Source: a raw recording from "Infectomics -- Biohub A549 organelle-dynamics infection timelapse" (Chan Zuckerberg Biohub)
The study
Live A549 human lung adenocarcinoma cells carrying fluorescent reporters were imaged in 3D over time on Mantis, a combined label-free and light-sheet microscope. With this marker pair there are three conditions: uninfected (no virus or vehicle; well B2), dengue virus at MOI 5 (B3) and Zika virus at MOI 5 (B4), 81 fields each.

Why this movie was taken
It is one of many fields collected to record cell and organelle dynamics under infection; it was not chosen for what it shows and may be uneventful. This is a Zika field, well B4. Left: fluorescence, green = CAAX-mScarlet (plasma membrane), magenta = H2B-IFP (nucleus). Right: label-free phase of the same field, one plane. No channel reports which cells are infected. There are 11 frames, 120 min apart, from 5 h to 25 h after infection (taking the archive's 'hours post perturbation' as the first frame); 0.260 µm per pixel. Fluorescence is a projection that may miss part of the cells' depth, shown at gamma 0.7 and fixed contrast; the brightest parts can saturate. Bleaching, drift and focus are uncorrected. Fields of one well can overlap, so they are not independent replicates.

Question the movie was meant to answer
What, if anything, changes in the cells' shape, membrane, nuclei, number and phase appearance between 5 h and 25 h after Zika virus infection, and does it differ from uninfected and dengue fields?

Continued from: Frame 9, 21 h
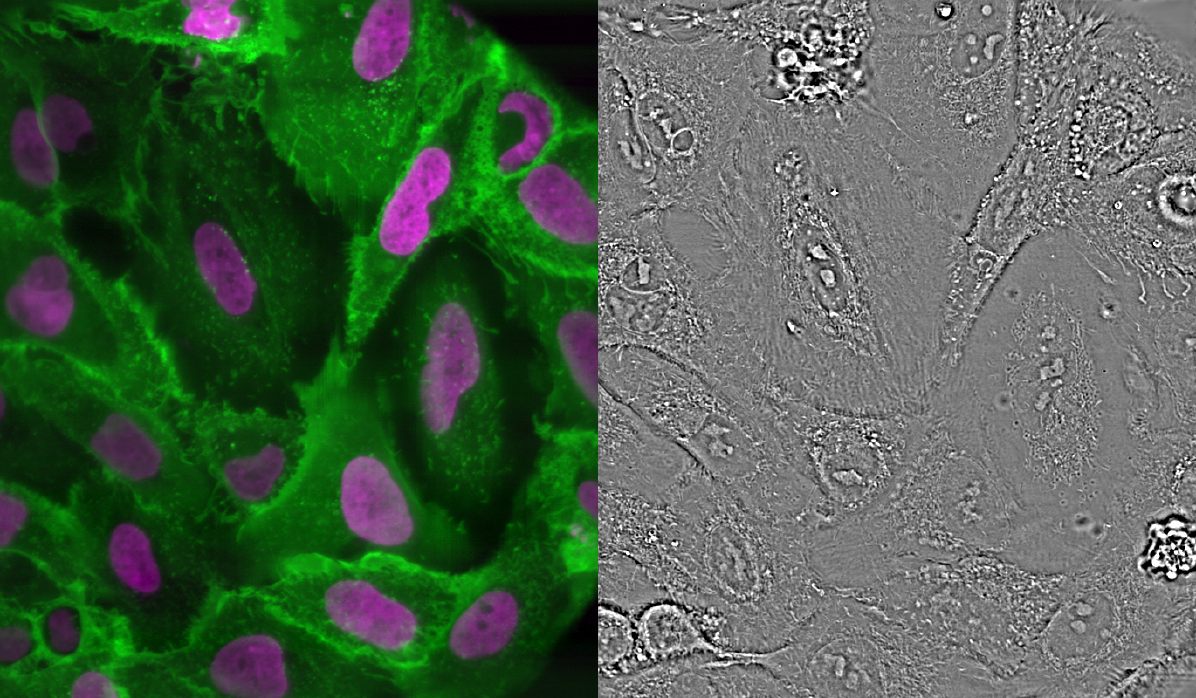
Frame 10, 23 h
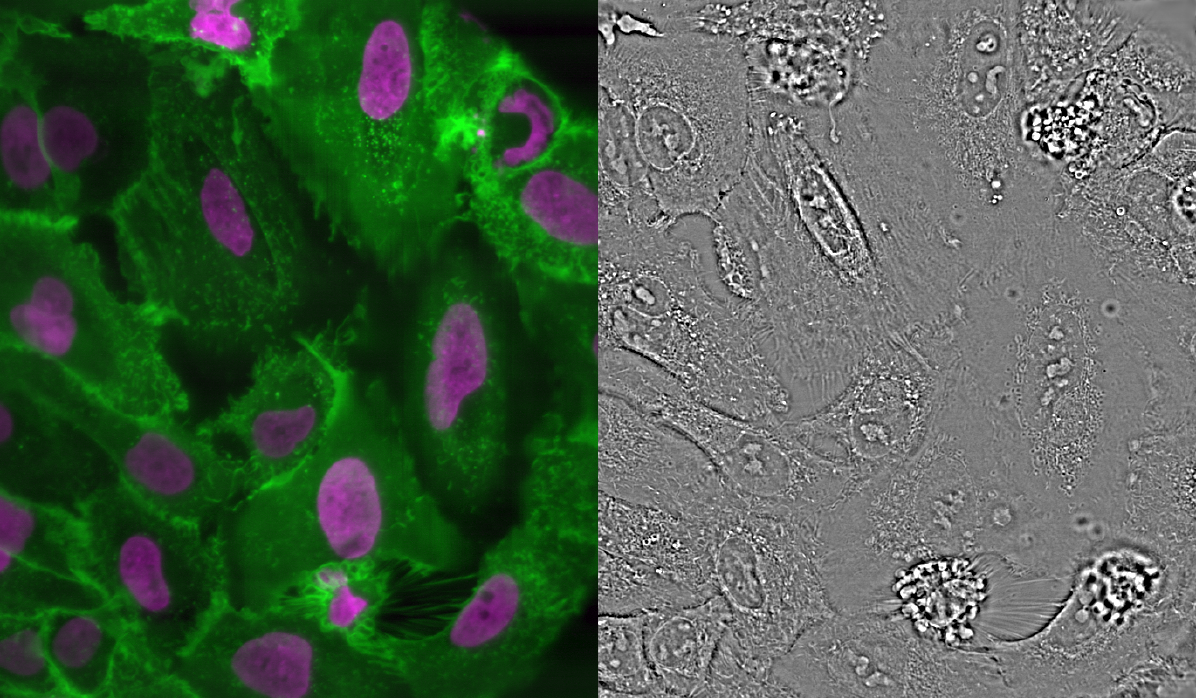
Cell death has sped up: two more cells have probably died by apoptosis within this interval. The cell squeezed between the pale cells, spread with an intact nucleus at 21 h, has vanished from that gap. A blebbed, CAAX-bright cluster with tiny H2B fragments now lies toward its upper-right end and is probably its remains. At the bottom, a well-spread cell has collapsed into refractile blebs around a small, bright H2B clump, while taut fibres still run to its neighbour, suggesting contraction outpaced adhesion release. The blebbed body beside that neighbour lacks clear H2B and may be the earlier lower-right remnant, displaced.

The top remnant stays blebbed without a nucleus of its own, as an apoptotic body would; the bright H2B next to it is the neighbour's. At lower left, the two new daughters have flattened and their nuclei have enlarged, so division and death proceed side by side. The central pale cell's left edge is pleated and drawn in, and its refractile nuclear rim is back, probably renewed tension; the right-hand pale cell stays flat. The CAAX-bright upper cell keeps a cluster of puncta beside its nucleus, already there at 19 and 21 h and possibly endosomes.

Clustering of deaths late in the movie fits a Zika cytopathic effect better than steady turnover, but light or local stress remains possible because infected cells are not marked.

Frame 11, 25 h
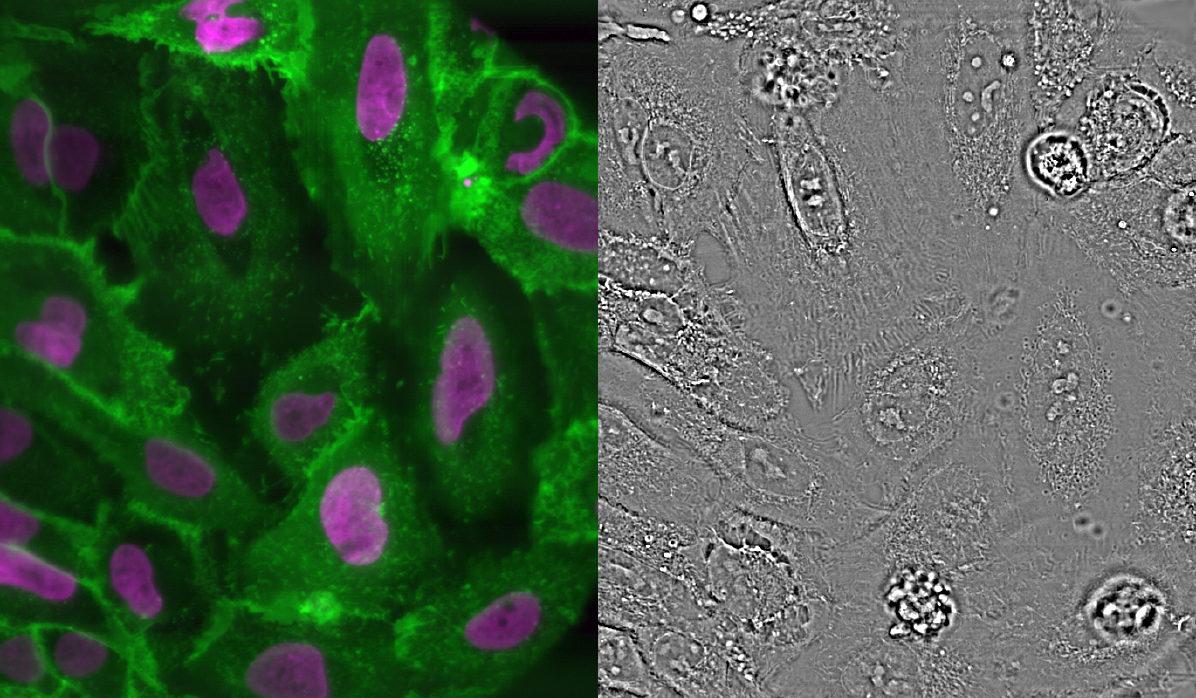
No new death is visible in this last interval, and survivors are closing the spaces left by earlier ones. At the bottom, the dying cell has lost its H2B clump, most CAAX membrane and taut fibres, leaving a compact refractile remnant while neighbours spread beneath it. The upper-right remnant has become a smooth sphere with only a speck of H2B, consistent with late apoptotic swelling or sealing.

At the top, the bright lobed H2B sits in a spread, CAAX-rich neighbour, with the dead cell's blebs beside it. At lower left, dark pockets have opened around an intact nucleus in phase; early cytoplasmic vacuoles or edges lifting off a neighbour would both fit.

The CAAX-bright cell has lengthened between the pale cells, keeping its perinuclear puncta. The central cell's nucleus is still refractile-rimmed, and the upper-right crescent nucleus still wraps its rounded zone.

By 25 h, scattered deaths among mostly intact, motile cells are compatible with a partial Zika effect. Three uninfected fields show no comparable blebbing collapse, though two of them overlap, while a dengue field does, so the deaths fit infection without proving it or singling out Zika.

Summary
A549 cells hold their sheet together by balancing adhesion, actin-driven protrusion and actomyosin pull. Zika is known to replicate on remodelled ER, which neither marker reports. From 5 to 11 h the cells mainly migrated: they released processes, respread and closed open substrate, and most retractions were reversible. Two probable divisions followed. By 15 h a rounded lower-left cell had been replaced by two dim-H2B cells, and by 21 h another lower-left nucleus had been replaced by two small ones with about 40% of its H2B signal each.

The first convincing death came at 13 h, when a spread cell collapsed into blebs. Further probable apoptoses appeared at 19, 21 and 23 h (two at 23 h), giving about five in all, though the parent cell at 19 h is uncertain. Neighbours moved into vacated space by 15 h and again by 25 h, so the sheet kept repairing itself. One upper-right nucleus became horseshoe-shaped by 15 h and a tight crescent by 21 h. At 25 h most cells were still flat, attached and motile.

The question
This movie and the comparison fields answer the question partly. Within this field, cell shapes changed continually through migration, and refractile blebbed remnants became more common late (15, 21, 25 h). Membrane changes were mainly blebbing in dying cells; CAAX puncta in the pale cells showed no lasting rise. Most nuclei stayed interphase.

Three uninfected fields, two of them overlapping, showed no blebbing collapse up to 25 h. A second Zika field showed one clear death, by 17 h, and a dengue field showed several from about 17 h onward. Approximate nuclear counts stayed level here (19 to 18) and in dengue (11 to 12), but rose in the uninfected fields (18 to 22, 16 to 22, 14 to 22) and in the second Zika field (13 to 21). Cells cross the field edges, so these counts do not measure survival. Lobed and horseshoe nuclei also occur in uninfected fields, so they are not a Zika sign.

The deaths therefore fit infection, unevenly and without separating Zika from dengue, but each virus came from one well and infected cells are unmarked. In another study, wild-type A549 sheets kept their confluence through six days of low-dose Zika (PMC7349056), so early death is not a given; dose and conditions differ.

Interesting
First, the upper-right nucleus wrapped around a rounded zone and stayed curved from 15 to 25 h. In Zika-infected A549 cells, replication vesicles cluster on one side of the nucleus (PMC13288479), but a vacuole, an enlarged Golgi-centrosome region or an engulfed cell would also fit, and an uninfected field has similar C-shaped nuclei. The shape is clear; the cause is uncertain. Staining for NS3 or dsRNA, ER, Golgi and LAMP1 would separate these. A notch in the broad cell above the central one resolved by 19 h, and that cell then died by 21 h.

Second, the central pale cell lost and regained its refractile nuclear rim several times while staying attached. This could reflect reversible changes in cell height or cytoskeletal tension. I am moderately sure that the change is reversible, but focus could contribute. Phase z-stacks with a myosin inhibitor would test it.

Third, an upper-left cell kept a small body with faint H2B against its nucleus from 5 h through most of the movie. It is probably a micronucleus, a common tumour-cell feature and present before any late viral effect. A lamin and DNA stain would confirm it.

Fourth, dark pockets opened around a lower-left nucleus at 25 h, and a dengue cell at the same time showed a far more extensive honeycomb. Early vacuolation is possible, with low confidence. Later imaging with ER, LAMP1 and viral stains, compared with uninfected cells, would test this.

